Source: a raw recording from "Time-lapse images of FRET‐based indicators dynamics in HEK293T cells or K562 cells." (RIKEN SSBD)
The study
The dataset tests FRET indicators of binding between clustered protocadherins, adhesion proteins of neuronal self-recognition, on neighbouring cells. Original and optimized linkers, and matched and mismatched pairs, are compared.

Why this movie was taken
It is one of several recordings of the matched chimera pair with optimized linkers. Two separately transfected live HEK293T populations were mixed and imaged 24 h later. Both express mouse γB2 with EC2-EC3 from γA3, lacking the intracellular domain; one carries the donor mTurquoise2 in EC1, the other the acceptor Venus in EC5. Top panel, cyan: donor (405 nm excitation). Bottom, yellow: acceptor excited directly at 515 nm, not a FRET channel. Both show the same 27.6 x 7.2 µm field at a cell-cell contact, one confocal plane. 60 frames, about 1.05 s apart, 0 to 62.0 s. Between frames 10 (9.4 s) and 11 (10.5 s), a brief full-power 515 nm pulse was aimed at an undrawn 2.8 µm circle, about 77% from the left and 52% from the top of each panel, to bleach Venus. If FRET occurs there, losing the acceptor should brighten the donor. Lightly smoothed, enlarged 3x (0.046 µm per pixel); fixed separate contrasts; no drift or fading correction.

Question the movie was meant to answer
Does donor or acceptor intensity change at the contact after the bleaching pulse, where, and how does it develop over the following minute?

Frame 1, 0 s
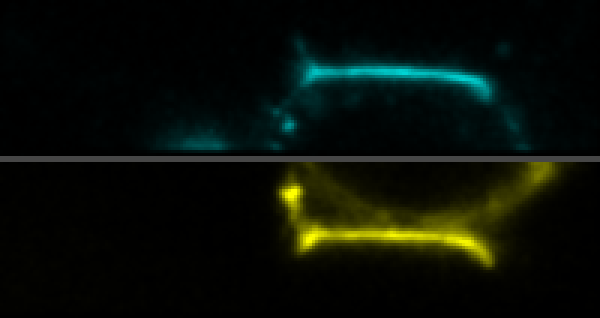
Two HEK293T cells are joined by a protocadherin adhesion about 8 µm long. Donor-labelled membrane runs faintly down from both ends of the contact, so the mTurquoise2 cell lies below. The Venus cell lies above, where a diffuse Venus band is probably protein still in its ER and secretory pathway, around a dark nucleus.

Clustered protocadherins are known to bind in trans as antiparallel dimers, EC1 to EC4 and EC2 to EC3. This places EC1 on one cell near EC4-EC5 on the other, which is why mTurquoise2 in EC1 and Venus in EC5 can report binding by FRET. Both chimeras carry the same γA3 EC2-EC3, so they should recognise each other. Without the intracellular domain, what holds them here is probably mainly extracellular binding.

The adhesion is already established: both proteins form one matching line, far brighter than the donor cell's free membrane, as expected if diffusing molecules are trapped by partners. Venus also gathers in a cluster beside the left end, and donor puncta nearby may be vesicles or membrane protrusions.

Co-enrichment shows apposition, not FRET. The pulse will destroy Venus near the curved right end; donors there should brighten if they were being quenched, while the left part serves as an internal control.

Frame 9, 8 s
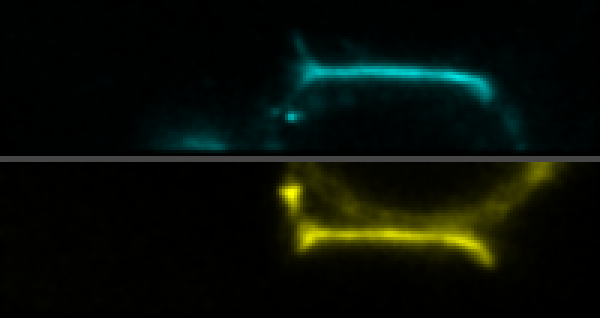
The adhesion holds steady through this baseline, before the bleaching pulse. Both protocadherins stay concentrated along the same membrane line, with no change in its length or curvature, so trapping and escape of molecules at the contact are probably close to balance. This does not mean the molecules are still: individual dimers could be exchanging without changing the totals.

Venus dims slightly along the whole contact while the donor line shows no clear change. A loss spread this evenly is probably bleaching from repeated 515 nm imaging rather than loss of adhesion, and it sets the slope against which the pulse must be judged.

The donor punctum below the contact's left end stays put until about 4 s, then moves roughly 0.4 µm toward the contact by 7 s and becomes more compact. A short, slow step like this fits a vesicle being repositioned or a protrusion tip bending; it does not reach the adhesion. The Venus cluster stays in place, as if anchored.

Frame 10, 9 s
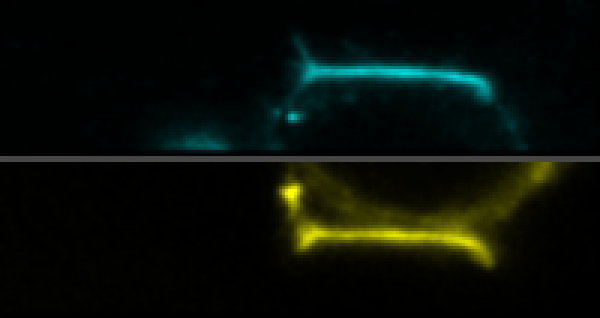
The adhesion has not visibly changed in this last frame before the pulse. Both protocadherins still fill the same membrane line, including its curved right end, where the pulse will be aimed. The donor punctum has stopped approaching the contact and the Venus cluster stays beside the left end, so neither is visibly delivering protein to the adhesion. Faint shifts in the Venus cell's diffuse internal pool are no larger than the flicker between frames.

This steadiness sets the reference: mTurquoise2 at the right end is not already rising, so an abrupt donor gain confined to that stretch in the next frame would point to release from quenching by Venus rather than to new protein arriving. If the donor stayed flat while Venus fell, FRET there would have to be weak or too small to detect, even though both partners are enriched.

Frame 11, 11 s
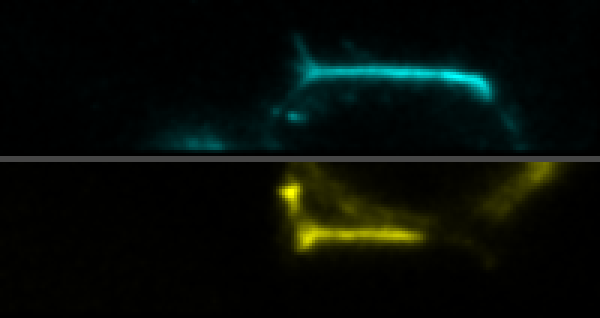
The adhesion now shows the response expected of FRET. The pulse destroys most Venus along the right third of the contact, about 3 µm, leaving only a faint trace at the curved tip. In the same frame mTurquoise2 brightens along that stretch, while the donor line to its left changes little. The donors there were probably being quenched by Venus on the opposing cell, which places many EC1 and EC5 tags within a few nanometres, as antiparallel trans binding predicts.

The donor line keeps its shape, so the adhesion itself appears intact: Venus has lost its fluorescence, but the protein probably remains bound. A gain this abrupt and local is hard to explain by new donor delivery. Photoconversion of Venus into a cyan-emitting form is an alternative, but no clear donor-channel signal appears where the pulse also erased part of the diffuse internal Venus.

The bleached edge is still steep, so bound Venus has mixed little so far.

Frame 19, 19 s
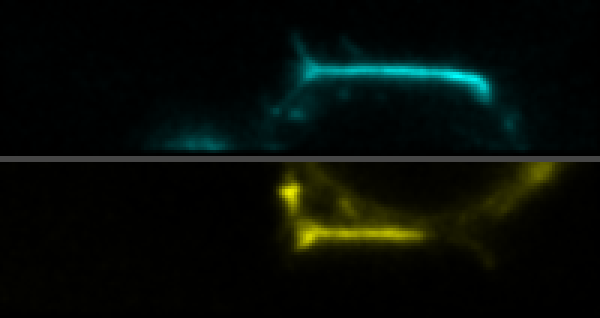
The adhesion holds its bound protein in place while the Venus cell's internal pool flows. Over the eight seconds after the pulse, Venus along the bleached stretch of the contact regains only about 2% of its former level; the trace at the curved tip strengthens a little, then levels off. This may be a small mobile fraction or Venus leaving a reversible dark state. The bleached edge has barely moved. By contrast, diffuse Venus beside the nucleus climbs from about a quarter to roughly 40% of its former signal by about 15 s, faintly reconnecting the pool. This partial return fits protein diffusing through continuous ER.

mTurquoise2 stays about 20% brighter along the same stretch, without spreading left, as expected if donors remain beside bleached partners.

The donor cell also holds out a thin process about 1 µm long from the contact toward the Venus cell, and it grows clearer. The Venus structure that sharpens and elongates beside the contact lies on this process and shares its outline. Venus is therefore probably gathered along a small donor protrusion, perhaps by trans binding, rather than only in an internal carrier.

The donor punctum near the left end dims and blurs, probably leaving the focal plane.

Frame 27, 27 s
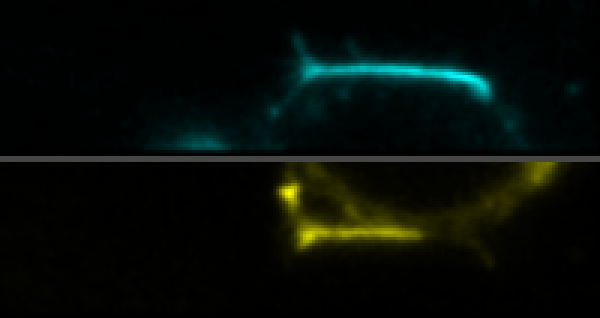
The adhesion still holds its proteins almost in place 17 s after the pulse. Venus has not visibly refilled the bleached right stretch, and the edge of the surviving line has neither advanced nor clearly softened. In other cells, membrane proteins diffusing freely at about 0.1 µm²/s would spread nearly 2 µm in this time, so most Venus here is restrained. Trans dimers and cis contacts could do this: γB4 lacking its intracellular domain forms ordered arrays at HEK293 contacts (PMC11830823). Crowding could also slow it, and the still edge alone cannot say which. The faint trace at the curved tip does not grow, so little fresh Venus seems to enter from the free membrane there either.

mTurquoise2 stays brighter beside the bleached partners. That persistence fits lasting release from quenching: unbleached Venus arriving would be expected to restore it.

The thin donor process reaching toward the Venus cell persists, and the Venus strand along it stays distinct through 27 s. Two proteins from different cells sharing one short outline suggest a small side adhesion around a protrusion, although one plane cannot show whether it lies on or pushes into the Venus cell. The donor punctum below the left end fades to a diffuse patch by about 22 s, probably leaving the focal plane.

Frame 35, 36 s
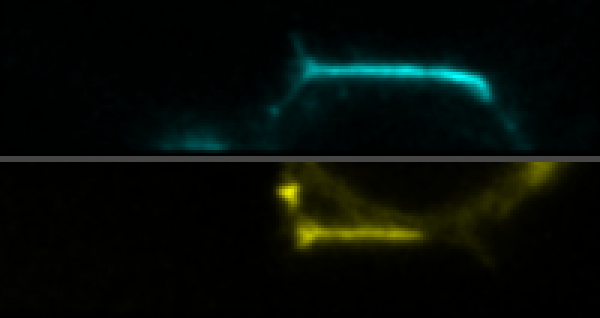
The adhesion still keeps bleached and unbleached Venus apart 26 s after the pulse, so its bound protein is barely exchanging along the membrane. The surviving Venus line ends within about 0.1 µm of its original edge; even diffusion at 0.01 µm²/s would probably have blurred it by about 0.7 µm. The weak trace at the curved tip does not build into a contact line, so delivery there remains undetectable.

mTurquoise2 stays about 20% brighter over the Venus-depleted stretch, consistent with sustained loss of FRET. This stable donor pattern does not show that the donors themselves are immobile, because a donor moving in would also be unquenched beside bleached partners; the stable Venus edge is the real evidence for slow exchange.

The thin donor process and the Venus strand along it remain distinct to about 31-32 s, then fade together by about 35 s. Their shared loss supports one structure, probably a donor-cell protrusion with Venus-cell membrane around it that retracts or leaves the focal plane. Independent ER reshaping in the Venus cell would not be expected to take the donor signal with it. The contact gains no visible Venus from it.

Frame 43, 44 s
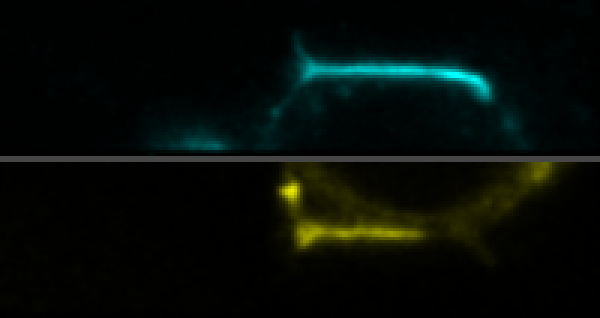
The adhesion remains nearly frozen 34 s after the pulse. Surviving Venus ends at the same point along the contact and the faint trace at the curved tip has not grown, so neither sideways exchange nor delivery from the free membrane is replacing bleached partners at a visible rate. mTurquoise2 stays brighter over that stretch, still consistent with lasting release from quenching.

Venus in the unbleached part dims slightly along its length, without selective loss at the boundary. Continued 515 nm bleaching is therefore more likely than protein escaping into the dark region. Bleaching should also slowly unquench donors there, but no clear gain appears; the effect may be too small, or offset by donor bleaching.

The Venus cluster stays anchored beside the left end. Strands in the internal pool flicker without adding visible protein to the contact.

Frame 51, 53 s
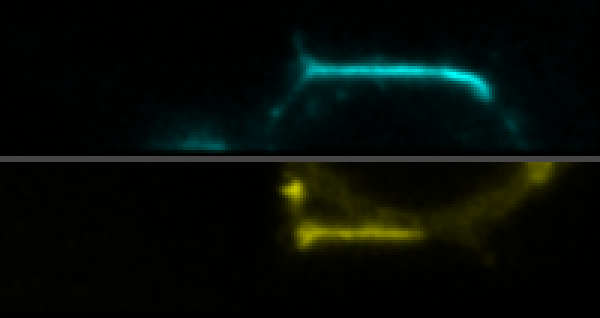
The adhesion still holds its Venus in place about 43 s after the pulse: the surviving line ends at the same point with a similar edge and the faint trace at the curved tip does not grow. The donor gain, however, begins to shrink. mTurquoise2 along the depleted stretch slips from just over 20% above its pre-pulse level at 44 s to roughly 17% by about 51 s, while the unbleached left part does not fall. Since no fresh Venus is seen arriving, renewed quenching is unlikely; unquenched donors may be bleaching faster under repeated 405 nm imaging, or the membrane may be tilting slightly out of focus.

The still edge shows slow transport along the contact rather than long-lived individual bonds: dimers could break and quickly re-form among the same crowded neighbours without moving the boundary, and a small mobile fraction could escape notice.

The Venus cluster beside the left end keeps its general position but dims gradually and becomes more wedge-shaped, with its peak shifted about 0.2 µm toward its own cell, so it is not rigidly fixed. Continued bleaching probably explains part of the dimming, with membrane reshaping or vesicles shifting in focus explaining the new outline. No material visibly leaves it for the contact, so it does not appear to feed the adhesion.

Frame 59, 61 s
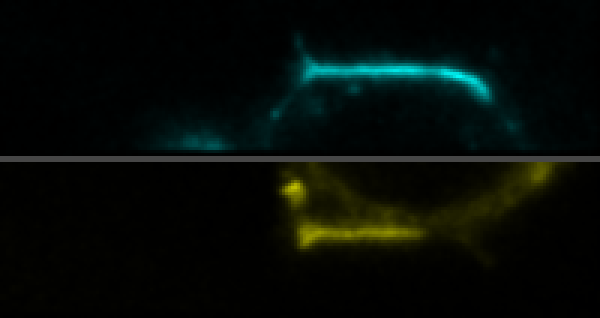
The adhesion keeps its bound protein in place about 51 s after the pulse. Surviving Venus stops at the same point and the faint trace at the curved tip gains nothing beyond flicker. mTurquoise2 remains brighter along the depleted stretch than before the pulse, but its gain has fallen from about 20% to roughly 11%. Venus has not returned there, so this decline is probably donor bleaching or a slight change of focus rather than partners re-forming FRET pairs. The abrupt gain still supports trans binding close enough for FRET; the still Venus edge shows only that the protein moves very little along the membrane, which crowding or cis contacts could also explain.

Inside the donor cell, a punctum just beneath the contact stays put until about 58 s, then travels roughly 0.6 µm in 3 s, mostly parallel to the adhesion, and sharpens. At about 0.2 µm/s, this is probably a vesicle moving briefly on the cytoskeleton or by confined diffusion. Its distance from the contact falls from about 1.2 to 0.9 µm, so no delivery is seen. A diffuse donor patch nearby brightens around 58-60 s, then dims, probably passing through focus.

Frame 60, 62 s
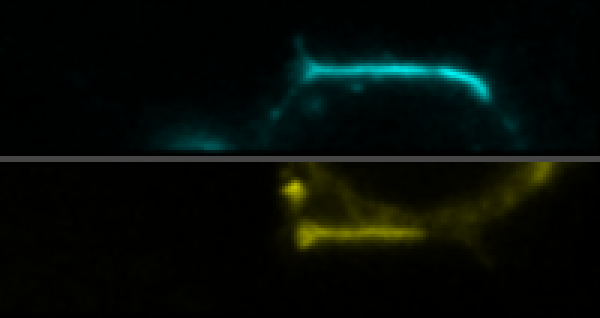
The adhesion does not visibly change in this last second, 52 s after the pulse. Surviving Venus still ends at the same point, the right stretch has not refilled, and mTurquoise2 there remains about a tenth brighter than before the pulse. The recording therefore answers its question with an abrupt, local donor gain when Venus was destroyed, which held for over half a minute and then lost about half its size without any return of Venus. This supports FRET across the contact, with little lateral replacement of Venus over a minute.

A short, dimmer spot in the donor line lies close to the Venus edge. It is a standing feature, about 20% dimmer than its neighbours since before the pulse, and Venus was also about 10% weaker there, so the bleaching did not create it. Both proteins may be sparser there, or the membrane may bend slightly out of focus. If sparser, the patch could locally hinder exchange, so the fixed edge may not reflect binding alone.

The donor punctum beneath the contact shifts only about 0.1 µm and stays nearly 0.9 µm from the contact, so it has not joined the adhesion. The step is small enough to be jitter of a vesicle rather than continued directed transport.

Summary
Two HEK293T cells adhere through matched protocadherin chimeras, which concentrate along one contact about 8 µm long. Known antiparallel trans binding, EC1 to EC4 and EC2 to EC3 (PMC8901172), places EC1 (mTurquoise2) on one cell near EC4-EC5 (Venus) on the other, close enough for FRET. Both proteins hold steady through the baseline (0-9.4 s), apart from about 9% Venus dimming that is probably imaging bleaching. By 10.5 s the pulse has removed about 90% of Venus from the right third of the contact, and mTurquoise2 there is about 20% brighter, as expected if donors were released from quenching. The donor line keeps its shape, so the adhesion probably stays intact with dark Venus still bound. The donor gain holds until about 46 s, then declines to roughly 11% by 62 s without any return of Venus, probably through donor bleaching or a slight focus change. The surviving Venus edge stays within about 0.2 µm, and the bleached stretch regains only about 2% of its signal. Internal Venus partly returns beside the nucleus by about 15 s. Surviving Venus at the contact fades by about a third from its starting level, probably from imaging. Bound Venus therefore exchanges very little along the membrane in a minute, although individual bonds may still turn over.

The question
Yes. Between 9.4 and 10.5 s, Venus falls sharply along the right 3 µm of the contact and mTurquoise2 rises by about 20% along the same stretch, complete in the first frame, while most of the unbleached left part changes by no more than about 4%. Venus stays low to 62 s; the donor gain persists but shrinks by about half after 46 s. A matched replicate from the dataset gains a similar 20%, while two mismatched recordings with comparable Venus loss gain only about 1-3%. This argues against photoconversion of Venus, and against direct photoactivation of the donor, which raised cyan protein signal by 10-15% in other work (PMC3072413). It supports FRET that depends on matched binding. The answer is only partial for FRET efficiency and specificity: few contacts were compared, protein densities cannot be matched between recordings, some Venus survived the pulse, and 1 s resolution hides faster steps.

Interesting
1. Internal Venus regains roughly 40% of its signal within 5 s, while contact Venus stays bleached. The cell may hold a mobile ER pool that supplies little protein to the adhesion within a minute. The static contact does not by itself show trans binding, because bleached Venus also fails to refill at the two mismatched contacts. An ER marker, longer recovery recordings, and mutants defective in trans or cis binding would show what holds the contact protein.

2. A thin donor-labelled process about 1 µm long projects from the contact toward the Venus cell. It emerges at about 4-9 s, is clearest at about 15-30 s and has largely faded by 35 s. A Venus strand shares its position, outline and timing, so it may be a protrusion with Venus-cell membrane adhering around it, or donor membrane being pulled into that cell. The overlap is clear; its nature is uncertain in a single plane. Fast z-stacks with membrane and endocytic markers would distinguish these.

3. The donor line is about 20% dimmer over a short spot beside the Venus edge throughout the movie, and Venus was also weaker there before the pulse. Sparse protein there could impede exchange, or the membrane may bend out of focus. Confidence is low. Z-stacks with a general membrane dye, and bleaching at other positions, would test whether the edge is equally stable elsewhere.

